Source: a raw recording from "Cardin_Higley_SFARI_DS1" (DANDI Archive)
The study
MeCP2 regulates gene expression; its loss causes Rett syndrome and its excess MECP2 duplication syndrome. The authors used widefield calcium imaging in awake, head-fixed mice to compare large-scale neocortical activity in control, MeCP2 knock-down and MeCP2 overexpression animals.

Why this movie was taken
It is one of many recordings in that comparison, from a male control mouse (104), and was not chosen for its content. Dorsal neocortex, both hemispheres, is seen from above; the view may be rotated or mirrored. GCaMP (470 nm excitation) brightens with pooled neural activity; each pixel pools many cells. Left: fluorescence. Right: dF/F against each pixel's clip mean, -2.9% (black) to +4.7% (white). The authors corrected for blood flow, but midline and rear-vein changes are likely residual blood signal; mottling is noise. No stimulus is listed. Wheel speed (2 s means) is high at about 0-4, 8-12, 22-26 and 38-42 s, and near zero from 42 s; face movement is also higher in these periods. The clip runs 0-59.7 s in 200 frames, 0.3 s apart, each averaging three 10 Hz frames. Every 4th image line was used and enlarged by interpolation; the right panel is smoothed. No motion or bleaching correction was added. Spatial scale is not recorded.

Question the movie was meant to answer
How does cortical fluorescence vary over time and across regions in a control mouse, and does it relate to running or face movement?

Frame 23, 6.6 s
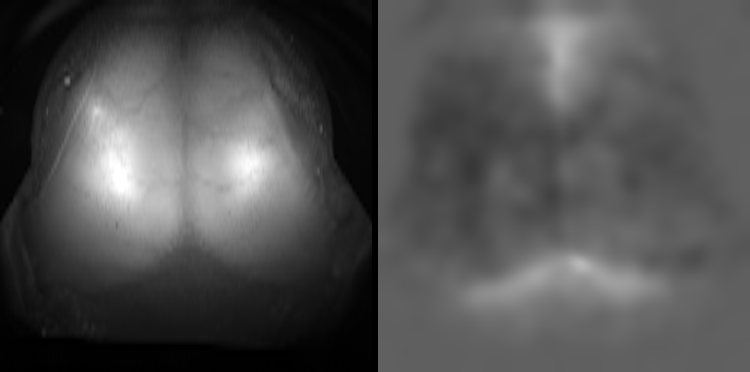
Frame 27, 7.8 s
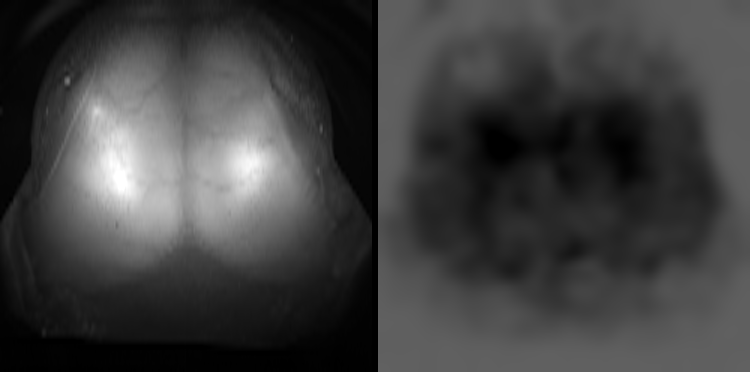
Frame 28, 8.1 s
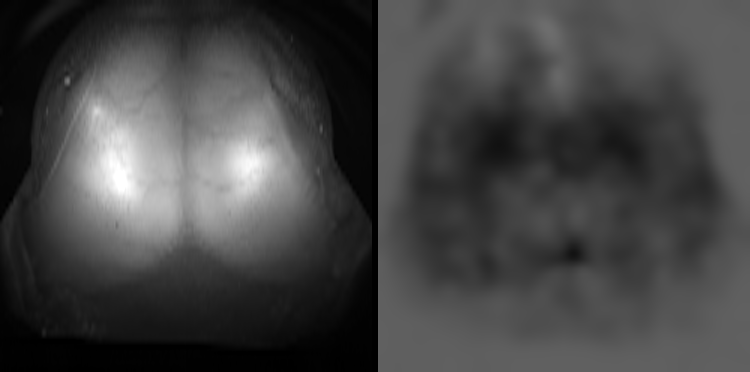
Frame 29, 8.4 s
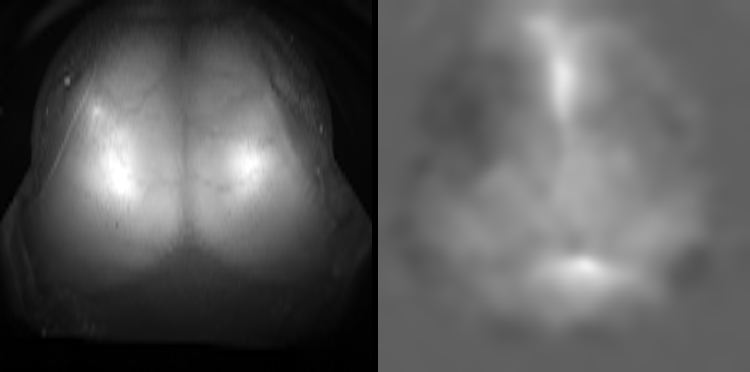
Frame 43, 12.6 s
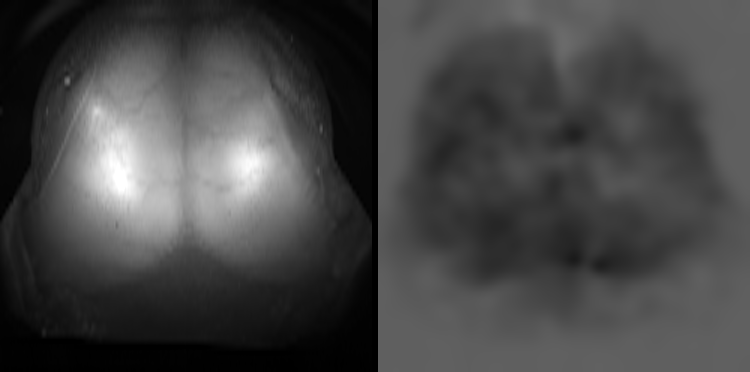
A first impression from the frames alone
Paired areas rise or hold as each run ends, while neighbouring cortex falls. Seen: late in all four runs (about 4.2-5.4, 11.7, 25.5-26.4 and 40.5-42.3 s) the pair rises or persists while posterior and lateral cortex declines. The clearest cases are the isolated foci at 11.7 s and the remnants at 26.7 and 42.3 s. After broad activations without clear running (6.0-6.6 and 52.8 s) the same areas drop early. Known: GCaMP clears slowly, but a general slow decay should not spare one pair only after runs. Inference: braking, final steps or postural adjustment may drive these areas separately from a shared arousal signal that has already fallen. The rear sinus dims at 41.1 s while the pair climbs, so venous signal explains this poorly. Only four bouts support it.

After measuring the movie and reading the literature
Likely limb cortex outlasts neighbours as runs end
In one control mouse, a pair of cortical patches, probably limb areas, was relatively brighter than other cortex around all 4 run ends in one clip and 3 in another, but this also happened without running and was not clear in two other mice.

Two tests the idea most needs, fast wheel or paw data and a calcium-independent channel, cannot be run on these movies. A third, whether the effect is absent without running, came out against it in one clip.

Running brightens the dorsal cortex of this control mouse, and the brightening fades when it stops. One pair of patches in the middle-front of the two hemispheres fades differently. After removing what it shares with the rest of cortex, the pair is brighter than expected around 4 of 4 run ends in the main clip. The excess peaks near the estimated stop and is gone within about two seconds; run starts show none. The top 8 of 83 tiles lie on the pair, and the five largest residual peaks are all at run ends. The result tolerates shifted stop times and ROIs. Motion and duplicated frames do not explain it. Frame averaging and smoothing blur it but would not choose this pair at these times.

The original wording is too broad. The pair rises while visual cortex falls in only 2 of 4 bouts. It falls late in the third, and the rest rises with it in most of the fourth. The first bout disappears when vein signals are regressed out.

The same mouse's second clip is positive at 3 of 3 stops, but not significantly after vein or lagged-speed regression. There, 7 of 11 falls without running are also positive, and the pair is visible with the wheel still. Control mouse 03 is not above chance, and mouse 101 shows nothing in an uneven recording. The claim is therefore limited to one mouse.

The likeliest reading is limb sensorimotor cortex following limb movement, at run ends and sometimes without running, while broader activity fades sooner. The limb identity and cause are inferred. Allowing for wheel speed a second earlier removes more than half of the main-clip excess. A separate stopping signal is possible but disfavoured. A blood-flow residue is not excluded, although the third bout's excess collapses within 0.6 s, fast for blood.

The nearest opened paper shows steady depolarisation of limb sensorimotor cortex through running beside transient V1 depolarisation. Another shows activity kept through spontaneous stopping. What remains new is only a sub-second excess near the stop, in one animal. No source paper was found; the record does not report it. I score it as a new case of a known kind.

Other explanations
1. Separate braking, last-step or posture signal: about 0.10. For: absolute rises in 2 of 4 bouts; 0.27 remains after 1-s lagged speed (p<=0.005). Against: the pair also outlasts non-run activations in the second clip, which the first reader named as refuting; bout 3 only falls late; mouse 03 fell early. Needed and not possible here: 10 Hz wheel, paw tracking.
2. Residual blood signal or imperfect correction: about 0.15. For: vein residuals are also high in bouts 1-2; vein regressors remove bout 1 and weaken the second clip. Against: bouts 2-4 keep 0.64-0.83; veins are quiet in bouts 3-4; the bout 3 residual falls from 1.48 to -0.38 in 0.6 s, while the blood response in a check has a 0.4 s lag and 1-2 s peak. Needed and not possible: a calcium-independent channel.
3. Slow indicator decay or higher gain in bright pixels: about 0.07. For: the pair overlaps the brightest raw fluorescence, slope 1.5-1.7. Against: linear and cubic fits leave 0.71 and 0.66, lags plus veins 0.39 (p<=0.005), best exponential filter 0.69-0.85 per reported window; main-clip non-run falls average -0.24.
4. Motion, duplicates, averaging or display scaling: about 0.03. The 0.3-s frame averages and 5-px smoothing can blur timing and focus edges but would not select one pair near run ends; dF/F against the clip mean sets the zero, not the relative timing. Saturation affects veins mainly, so vein regression is imperfect.

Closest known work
Nearest: PMC5883328 (opened), widefield voltage imaging. Limb sensorimotor cortex is steadily depolarised through bouts of any length while V1 and auditory cortex depolarise then hyperpolarise. Same: limb region keeps up while other areas fade. Differs: voltage, aligned to bout onset, barrel cortex hyperpolarised. Left as new: only the sub-second selective excess near the stop, in one mouse.
PMC10120783 (opened): widefield calcium imaging. S1 nodes most active in steady spontaneous walk; increases persist through spontaneous stopping with further rise in anterior M2. Same: activity kept at stopping. Differs: extra rise is anterior M2, and acceleration rate had no significant effect.
PMC10986998 (opened): forelimb and hindlimb somatosensory areas contribute most to decoding moving versus resting. Differs: no run-end analysis in the passages read.
PMC5383702 (opened): M1 calcium leads V1 by about 100 ms at locomotion start; no offset result in the passages read.
PMC10410056 (opened): S1 two-photon during locomotion; nothing on stopping in the passages read.

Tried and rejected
Run specificity: holds in the main clip (0 of 9 non-run falls above +0.21), fails in the second clip of the same mouse (7 of 11 positive, up to +0.94). An earlier comparison of 7 run ends with 8 non-run falls gave p 0.004, but its non-run falls came only from the main clip, so I withdraw it as evidence. Motion and duplicates: rejected. Gain, exponential filter and lagged rest of cortex: do not remove the main-clip excess. Veins: remove bout 1 only. Unlagged speed: little effect in the main clip (0.69); 1-s lagged speed removes over half. Residual against 2-s speed bins: r 0.14 same bin, 0.69 with the previous bin, so lagged speed tracking is open. Half-fall delays do not separate run ends from other events: bouts 1 and 2 give -0.15 and 0.01 s, and a non-run event gives +0.56 s with residual -0.37. A check failed and one search was refused.

